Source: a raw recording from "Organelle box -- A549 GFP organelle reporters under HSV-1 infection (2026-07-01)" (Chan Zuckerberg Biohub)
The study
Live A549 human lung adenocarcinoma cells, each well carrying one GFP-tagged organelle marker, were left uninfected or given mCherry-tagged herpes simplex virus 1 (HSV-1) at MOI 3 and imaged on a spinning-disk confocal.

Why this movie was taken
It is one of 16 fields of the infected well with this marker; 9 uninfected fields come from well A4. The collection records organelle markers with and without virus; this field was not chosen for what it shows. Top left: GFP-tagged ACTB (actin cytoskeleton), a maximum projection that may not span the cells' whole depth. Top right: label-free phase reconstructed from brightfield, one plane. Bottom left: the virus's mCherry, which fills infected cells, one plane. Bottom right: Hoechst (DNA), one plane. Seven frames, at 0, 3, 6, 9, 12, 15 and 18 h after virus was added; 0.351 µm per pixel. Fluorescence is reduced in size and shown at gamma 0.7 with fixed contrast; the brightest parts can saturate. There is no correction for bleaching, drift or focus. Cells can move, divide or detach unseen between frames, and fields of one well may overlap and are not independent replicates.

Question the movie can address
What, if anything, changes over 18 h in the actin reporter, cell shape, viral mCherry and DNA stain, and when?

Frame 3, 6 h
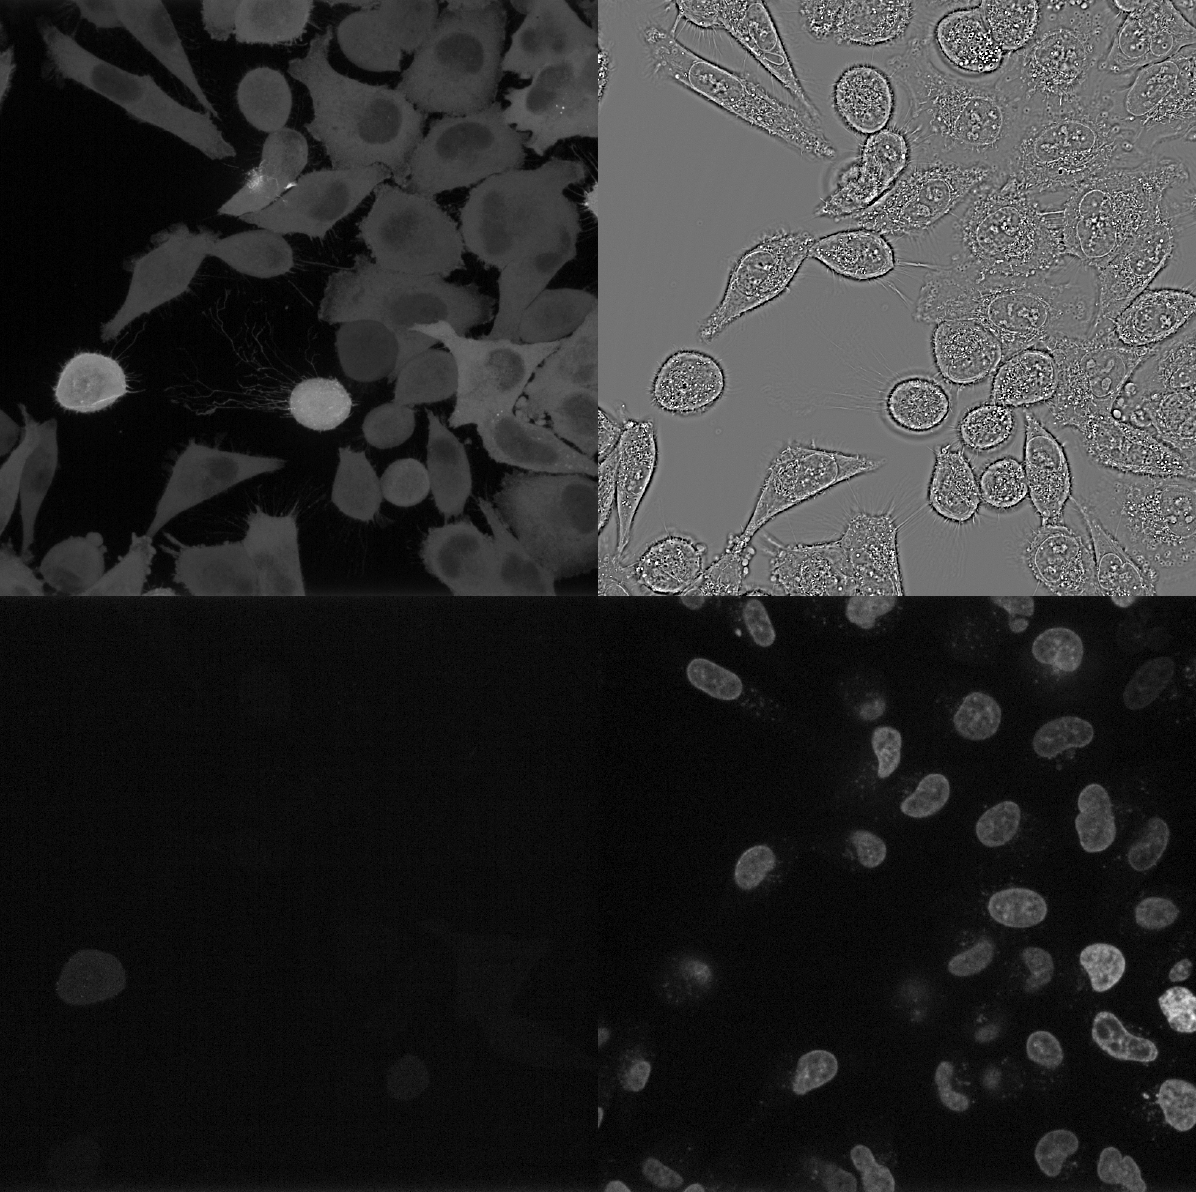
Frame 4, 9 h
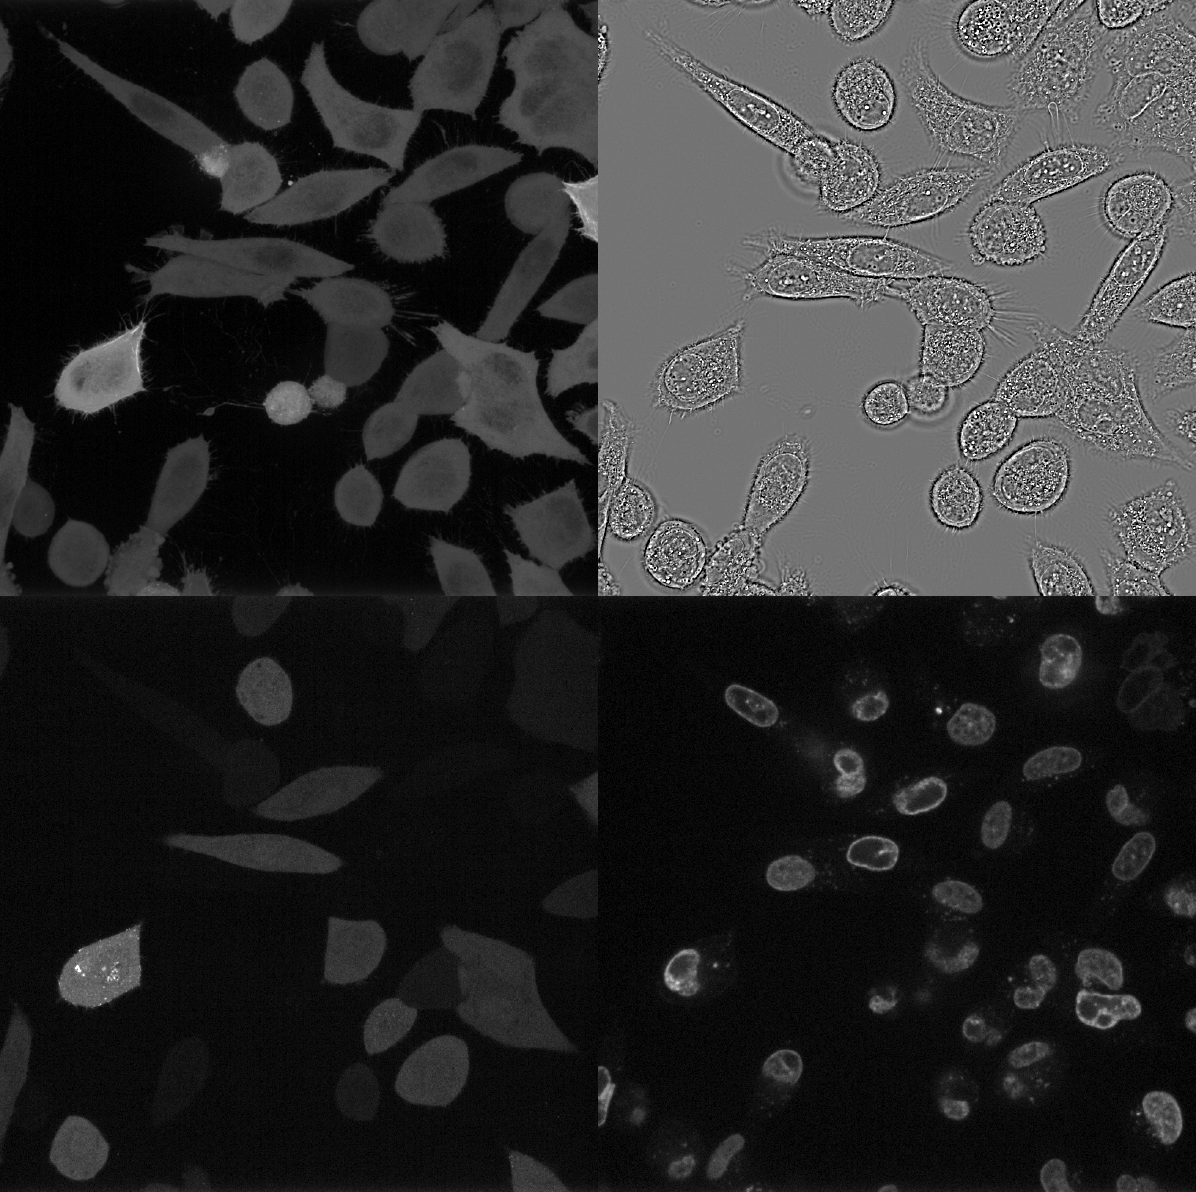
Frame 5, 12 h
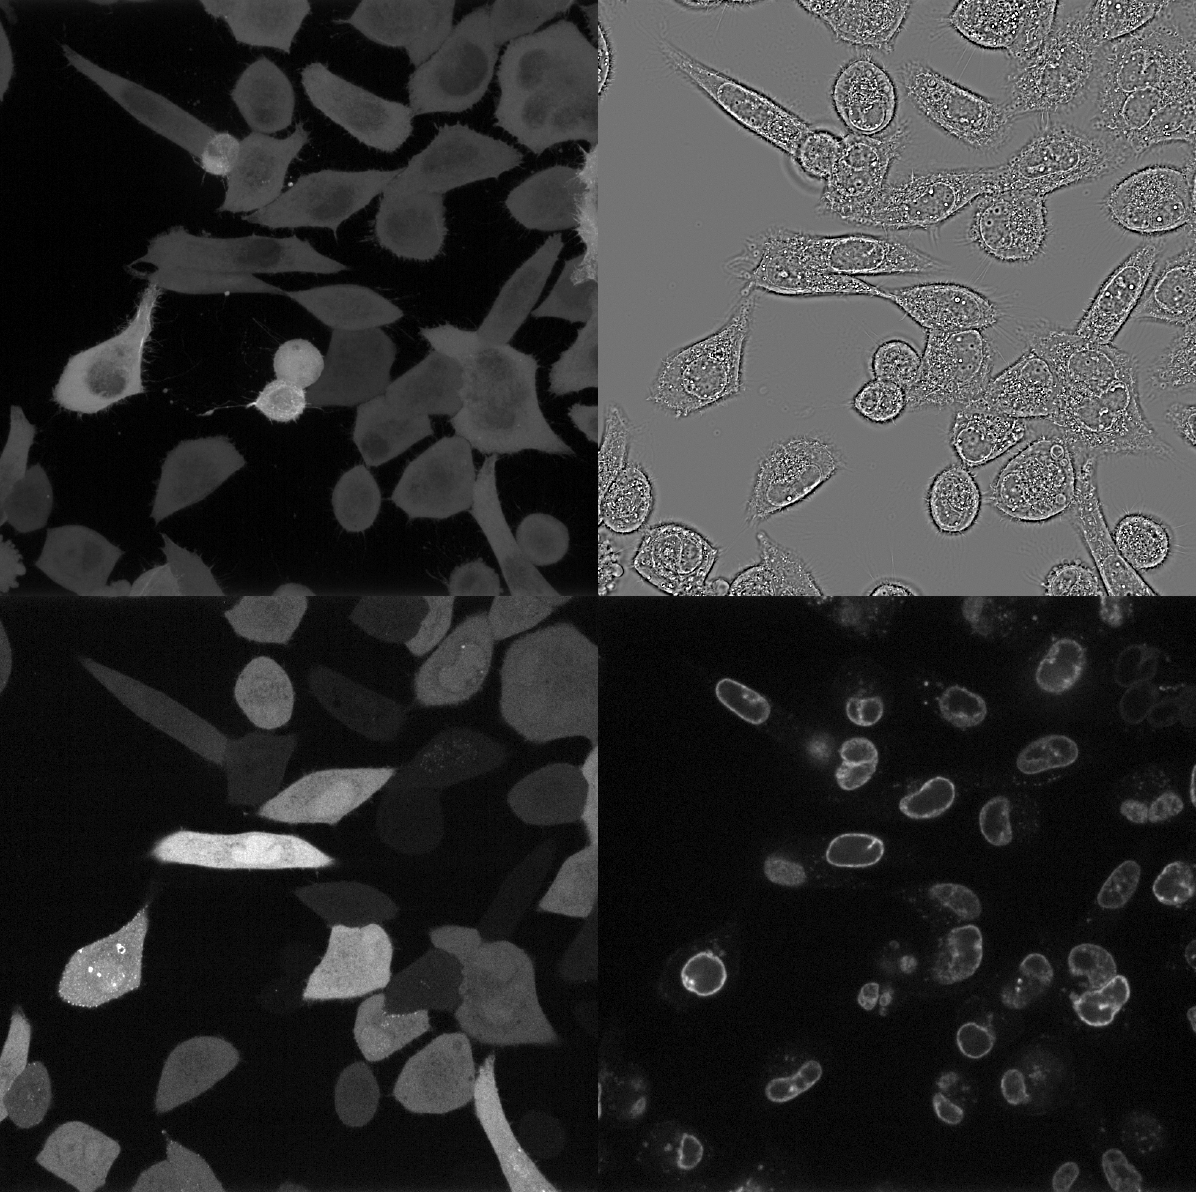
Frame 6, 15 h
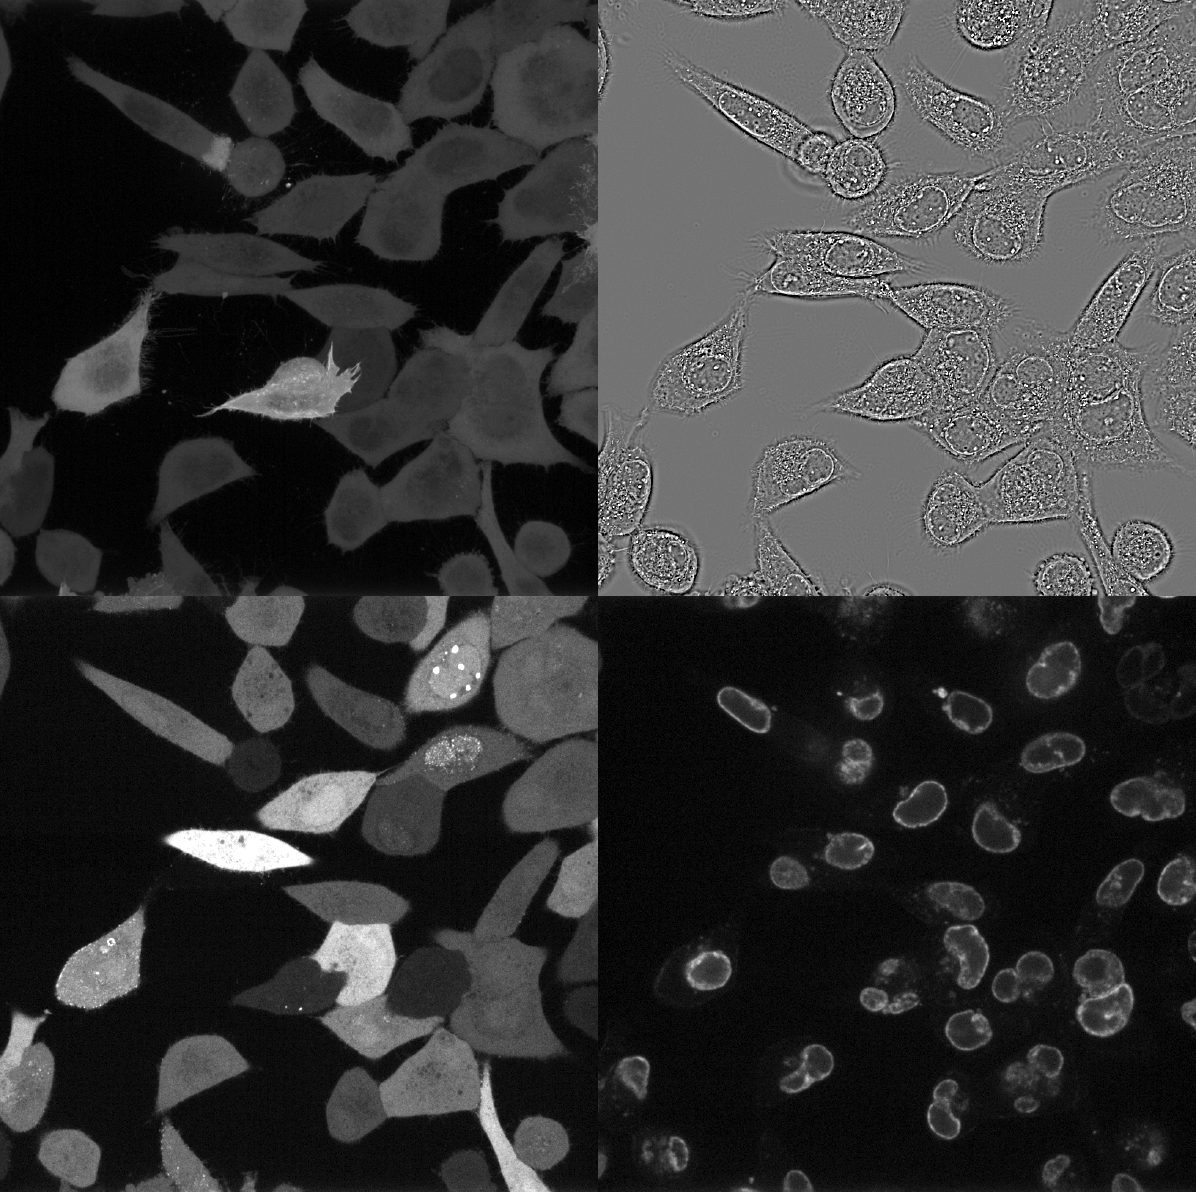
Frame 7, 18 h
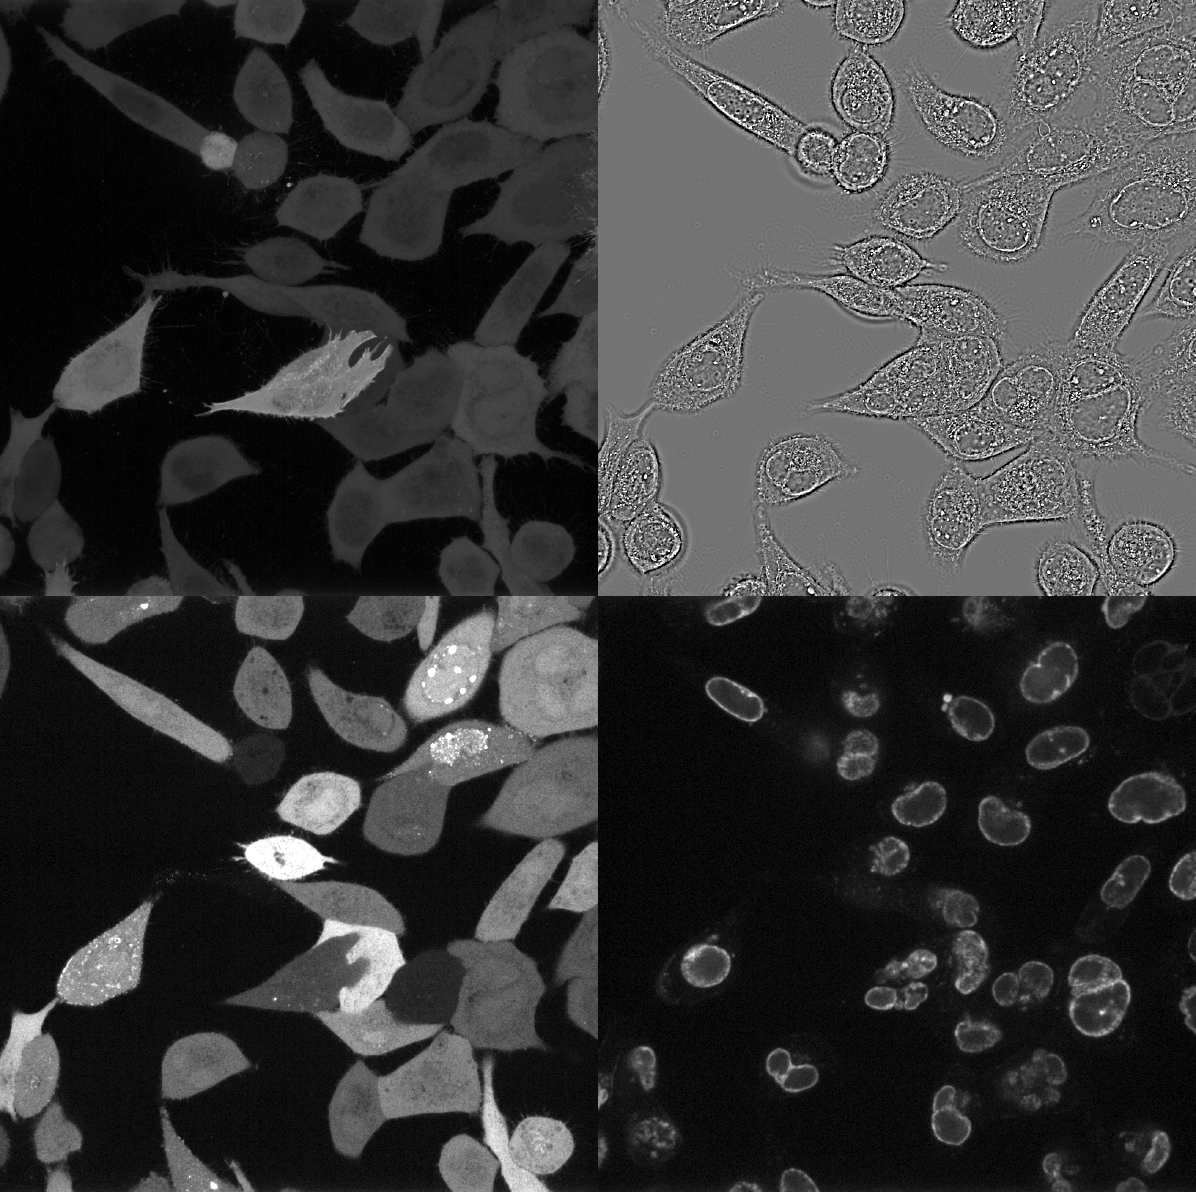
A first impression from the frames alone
Viral mCherry forms two distinct nuclear patterns in adjacent cells: many fine granules in one, several large round foci in the other. Seen: most infected cells carry smooth mCherry through 18 h. One weakly expressing cell shows fine nuclear granules at 12 h that become brighter, lobed domains by 15-18 h. Its neighbour goes from a few specks at 12 h to several large, compact foci at 15 h that persist at 18 h. Puncta also appear in the granular cell's cytoplasm by 18 h. Expression level alone does not explain this, because the brightest cells stay diffuse and the granular cell is dim. Known: HSV-1 builds replication compartments and capsids in the nucleus. Inference: the cells could be at different assembly stages, or carry a different viral genome (for example a recombinant or defective variant shared locally), or hold condensates or aggregates of the reporter. That the two cells are adjacent may be chance.

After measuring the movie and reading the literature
Viral red label forms grains in some nuclei
In a minority of herpes-infected cells the virus's red label gathers into grains or larger round spots inside the nucleus, often both in one nucleus, while most cells look evenly red; similar patterns are already described for herpes capsid proteins, but what the red label is attached to here is unknown.

Herpes simplex virus replicates and assembles capsids inside the nucleus. Here the viral mCherry looks even in most cells, and the first reader noticed two neighbours in which it does not. That is confirmed. One nucleus goes from a single spot at 12 h to seven of about 2 µm at 15 and 18 h. Its neighbour holds about thirty grains that brighten and merge in the Hoechst-poor part of the nucleus. Neither has an actin counterpart, and two uninfected fields show no such spots. Since mCherry and Hoechst are single planes, projection did not create them, though saturation rounds and enlarges the foci.

The pair is not exceptional, nor is the granular cell dim after 12 h. All three other infected fields contain punctate cells. An automatic count gives 17 of 123 nuclei at 18 h, but inspection shows that only 7 of 13 such cells are clearly nuclear cases. The apparent clustering mostly fades when split nuclei are merged: p 0.48, 0.03 and 0.25 at 12, 15 and 18 h.

The two patterns are better seen as extremes than as types. Four of the seven clear nuclear cases show grains and large foci together or in succession, and the granular cell itself gains foci by 18 h. A clean sequence from grains to foci appears in one cell only, where a change of focal plane is not excluded and the largest-object size does not follow the median. A different viral genome for each pattern is therefore unnecessary, but not disproved.

The nearest published result is that of Nagel and colleagues, who scored 'grainy' and 'aggregate' HSV-1 nuclei and showed that tags on the capsid protein VP26 promote aggregates. Puncta in cytoplasm, at cell edges and in extracellular trails fit a label carried by viral particles. Capsid identity is an inference: the record names no fusion partner, and no capsid stain exists here.

What remains open is the even majority. Of 86 nuclei followed from 12 to 18 h, 63 never reached three spots and seven had them throughout, sixteen changing class. The majority survives a looser threshold (54 of 86), but the number with no spot at all falls from 53 to 28, and planted spots were missed in about half of bright nuclei. With one plane and three-hour frames, some even nuclei may be undetected punctate ones. A mixed stock, a lasting cell state or assembly stage could each contribute. Plaque-purifying even and punctate isolates, asking whether each breeds true, and staining for VP5 would decide. As it stands this is a known kind of nuclear behaviour in a new setting, from one well.

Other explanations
1. Mixed stock: a minority genome carries a particle-bound mCherry, the majority a soluble one. Compatible with the main explanation. For: 7 of 86 tracked nuclei are punctate at all of 12, 15 and 18 h against about 0.5 if frames were independent (14 and 7 of 86 at looser and stricter thresholds). Against or neutral: 16 of 86 change class, any persistent cell state would do the same, and no genotype is known. About 30% that it contributes.
2. Condensates or aggregates of free mCherry, or recruitment to host bodies. Against: in the granular cell grains are present at low mCherry (0.04). For: not excluded without the reporter's identity. About 20%.
3. Assembly stage alone, with the even cells not yet there. 28 nuclei stayed even although mCherry exceeded 0.15 at 12 h, but the detector misses about half of bright cases and faint spots, so this is weakened, not excluded. About 15%.
4. Locally shared variant. Punctate nearest-neighbour pairs 8 vs 2.7 expected at 15 h (p 0.01); after merging split nuclei 4 vs 3.5, 7 vs 2.7, 4 vs 2.4 at 12, 15, 18 h (p 0.48, 0.03, 0.25). Not established.
5. Imaging artefact. GFP is a maximum projection, but mCherry and Hoechst are single planes, so projection cannot place cytoplasmic dots into these two nuclei; no averaging was used. Saturation and downsizing can merge grains into round blobs and hide weak ones, and a single plane can make a punctate nucleus look even. The pattern itself as an artefact: under 3%; the even majority being partly one: possible.

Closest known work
PMC3432071 (opened in part), nearest. SAME: HSV-1 nuclei scored as none, single, grainy (many capsids) or aggregate; tagged VP26 gives nuclear grains, cytoplasmic capsid dots and large nuclear aggregates depending on tag, cell type and time; wild type forms aggregates late. DIFFERENT: fixed Vero cells, known constructs; almost 90% of wild-type-virus nuclei have many capsids by 8 h. Left as new in the passages read: an evenly labelled majority beside a punctate minority within one well, followed live, and grains and foci within one live nucleus.
PMC4664988 (review, opened in part). SAME: nuclear 'assemblons' are dead-end capsid-protein aggregates depending on expression and tag dimerisation. DIFFERENT: no single-cell time course in the passages read.
PMC3116869 (not opened, abstract): VP26-mRFP accumulates in nuclei whereas a free reporter fills cells, in PRV.
PMC12716837 and PMC5977239 (not opened): capsid-tagged HSV.
PMC9431706 and PMC5138200 (not opened): few HSV genomes active per cell, relevant to the mixed-stock idea.

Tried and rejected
The focal mask in a check leaked into cytoplasm; a check replaces it. The p99/median score failed on background nuclei and on saturated foci. Local maxima at 9 h in the granular nucleus are noise. Hoechst rim/core ratio did not separate groups (p 0.94) and failed to register margination plain by eye, so it is no evidence of equal stage; group nuclear/cytoplasmic ratio also did not differ (0.96 vs 0.98, p 0.96). Punctate and other nuclei did not differ in brightness (p 0.59-0.96), but planted spots were recovered in only 10-11 of 19 bright nuclei, so independence from expression is withdrawn. My earlier statement about the phase panel's drift or focus had no measurement behind it and is dropped, as is the claim that the patterns are shown to interconvert. Linking by nearest position can swap cells.

